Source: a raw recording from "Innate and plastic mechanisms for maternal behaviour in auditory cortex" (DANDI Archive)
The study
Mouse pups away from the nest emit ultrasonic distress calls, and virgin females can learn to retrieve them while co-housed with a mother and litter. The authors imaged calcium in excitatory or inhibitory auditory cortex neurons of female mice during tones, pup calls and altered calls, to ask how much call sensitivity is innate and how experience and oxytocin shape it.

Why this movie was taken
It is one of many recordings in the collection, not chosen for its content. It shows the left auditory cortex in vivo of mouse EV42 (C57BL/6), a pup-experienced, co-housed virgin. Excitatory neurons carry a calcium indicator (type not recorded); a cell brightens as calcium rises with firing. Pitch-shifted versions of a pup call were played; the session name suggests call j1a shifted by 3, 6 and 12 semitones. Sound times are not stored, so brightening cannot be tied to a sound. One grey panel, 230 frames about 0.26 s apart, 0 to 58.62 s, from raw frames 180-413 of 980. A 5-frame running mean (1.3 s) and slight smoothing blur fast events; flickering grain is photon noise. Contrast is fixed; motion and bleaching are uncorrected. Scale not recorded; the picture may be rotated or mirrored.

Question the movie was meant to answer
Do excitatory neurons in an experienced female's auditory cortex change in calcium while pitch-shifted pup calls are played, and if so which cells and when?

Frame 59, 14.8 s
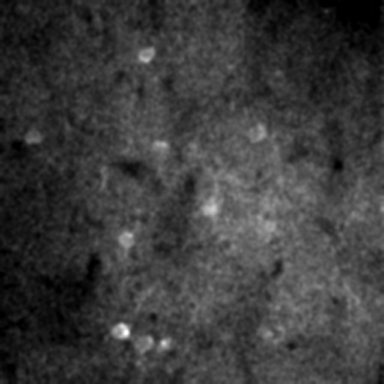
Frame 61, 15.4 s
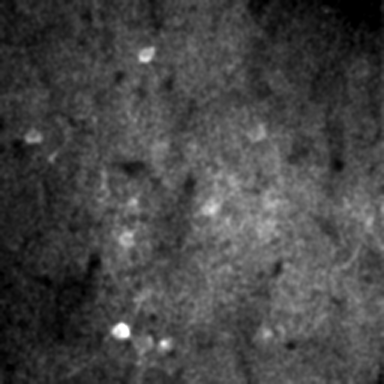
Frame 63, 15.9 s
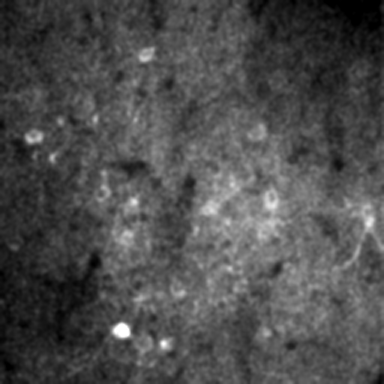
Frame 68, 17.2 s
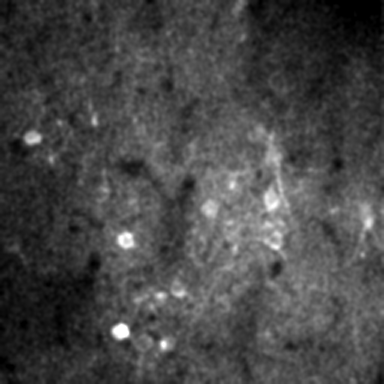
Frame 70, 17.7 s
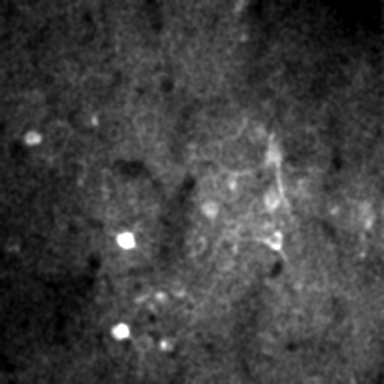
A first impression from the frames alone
Field-wide rises recur on a clock, in a large, moderate, near-absent order, and the far-left cell follows them. Seen: the neuropil peaks near 16.1, 26.1, 46.8 and 56.8 s (about 29, 9, 24 and 13% above rest by the notes), with almost nothing near 5 and 36 s. The far-left cell strengthens clearly at 15.9-17.2, 46.6-48.1 and 56.8-57.3 s and perhaps slightly at 26.6 s, so it looks like the soma most faithful to the schedule. Points of process around it light at 6.1-6.7 s and again at 15.9-16.6 s, and one faintly at 26.6 s. The step that is silent in the neuropil may therefore still drive a small local group. Inference: a repeating set of three sounds with unequal drive fits, and the session name suggests three pitch shifts. Scheduled arousal or movement is an alternative. Only two cycles are shown.

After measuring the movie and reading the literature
Shared sound clock found; three-sound order unproven
In 11 of 17 expected moments across recordings from three mice, the auditory cortex brightened on one shared clock of about 10.2 seconds, so these rises are very probably answers to sounds, but the idea that three pitches give a strong, a moderate and almost no response rests on six moments in one mouse and is unproven.

What cannot be tested comes first: sound times, sound labels, silent trials and body video are missing, so neither cause nor pitch order was tested directly.

The brightening is real. In EV42 the neuropil exceeds the off-clock 95th percentile at 4 of 6 steps, one of them narrowly, and is near rest at the two steps the reader called silent. Motion explains 5% of it, saturation is negligible, and several cell bodies do not join in.

The clock is the firm result. Responses begin near multiples of 40 raw frames, about 10.24 s, counted from the start of the recording. The same period and phase appear in 3 of 3 pitch-shift recordings, each from a different mouse; 11 of 17 steps pass the threshold. In the two mice that did not suggest the period, 40 is the best of 25 to 60 (p = 0.0004). The clips begin at different phases of this clock, so cutting or averaging cannot have produced it. An animal's own arousal rhythm should not agree across mice. I infer sound-evoked activity in these three recordings. Against this, EV30 is weak (2 of 6 steps) and moved more, although its clock survives motion regression; the three tempo recordings show no clock (2 of 16 steps).

The order is weak. In EV42, steps three apart have similar sizes, but six steps cannot give a chance level below 1 in 15, and maps match in only 1 of 3 pairs. EV38 answers almost equally at 5 of 5 steps, and EV30's similar maps fall at steps 13, 15 and 18, which no three-sound rotation gives. Unequal pitch drive, another order and plain variability all remain open.

The far-left cell responds strongly at 3 of 6 steps, but two other cells follow the neuropil equally well. The nearby processes lit at silent step 5 do not light at step 8: 0 of 2 repeat.

Stimulus-driven, coherent neuropil is already known, the nearest paper opened being PMC5519560 in visual cortex. Call-evoked activity is the subject of the source study by its abstract; the paper itself could not be opened. What is left is a recovered schedule that would let others fold all the expected presentations and add the true sound list.

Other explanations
1. Arousal or movement on its own schedule. Against: same frame-locked phase in 3 of 3 mice; neither shift size nor frame-to-frame speed is locked to the clock in any of the three (p 0.18 to 1.0). Image shift is a poor proxy for body movement, so sound-evoked movement or arousal stays possible. About 0.05 as sole cause.

2. Variability, adaptation or state with similar sounds. For: spontaneous activity in many cells, 2 of 3 lag-3 map pairs unmatched, p = 0.067. Against: EV38 gives 12-14% at 5 of 5 steps, though in another mouse. About 0.33 for the unequal sizes.

3. Unequal drive in another order: pseudorandom, blocked or four sounds. In EV30 similar maps fall at steps 13, 15 and 18 (0.30-0.38), which no three-step rotation gives; in EV38 the best pair is 12-13 (0.51). Lag 4 fits EV42 amplitudes badly (378). About 0.20; it overlaps with unequal pitch drive.

4. Camera, focus, motion or display artefact. Against: flat somata, different cells on different steps, 5% motion variance in the main movie. About 0.02.

5. The silent step drives a private local group. Against: 0 of 2 satellites repeat at step 8, and both also respond at step 6 and step 7. About 0.07.

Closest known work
NEAREST OPENED: PMC5519560 (passages): mouse V1 neuropil is strongly stimulus-driven, more reliable than adjacent somata and coherent to at least 200 um. Same kind of signal; differs in area and stimulus. What is left as new is only the recovered 40-frame schedule in these files and an unproven inequality between presentations of pitch-shifted calls.

PMC4073926 (opened, passages): rat A1 prefers original over temporally transformed ultrasonic calls. Same idea of altered calls; electrodes, rats, tempo not pitch.

PMC5830453 (opened, passages): sparse A1 responses and maternal plasticity of call coding; no pitch series in the passages read.

PMC13321355 (opened, passages): cites raised call responses in left A1 after experience; own data are c-Fos.

PMC8387235 (opened, passages): call responses in auditory cortex grow during co-housing; tetrodes and photometry.

PMC7677212 (source; opening failed): same dataset, known only by the abstract in the record.

PMC11538960 and PMC7275866 (abstract openings only): two-photon responses to ultrasonic calls in development; tuning to frequency trajectories in female mice.

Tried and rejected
Motion, saturation and a global light change: rejected for the main movie. Motion regression in EV30, where shift correlates with neuropil (0.53, -0.37; R2 0.40): the clock survives. Far-left cell as the most faithful: not established; my first reading that two cells beat it also failed, as they are tied. Private group at the silent step: not repeated. Three-step rotation: EV38 amplitude p = 1.0; EV30 p = 0.067 but its maps disagree. Period 40 in tempo movies: not detected, pooled p = 0.44, individually 0.14, 0.19 and 0.99; these are not silent controls.

PROCESSING: clips start at raw 180, 372 and 508, i.e. 20, 12 and 28 modulo 40, so excerpting cannot create a common phase; a 3- or 5-frame mean cannot create a 40-frame period, but it smears onsets by 1-2 frames and probably explains part of the half-rises at 0 or before. The excerpt of six steps does limit the order, and may have caught a chance sequence. Folding all 980 frames was impossible.

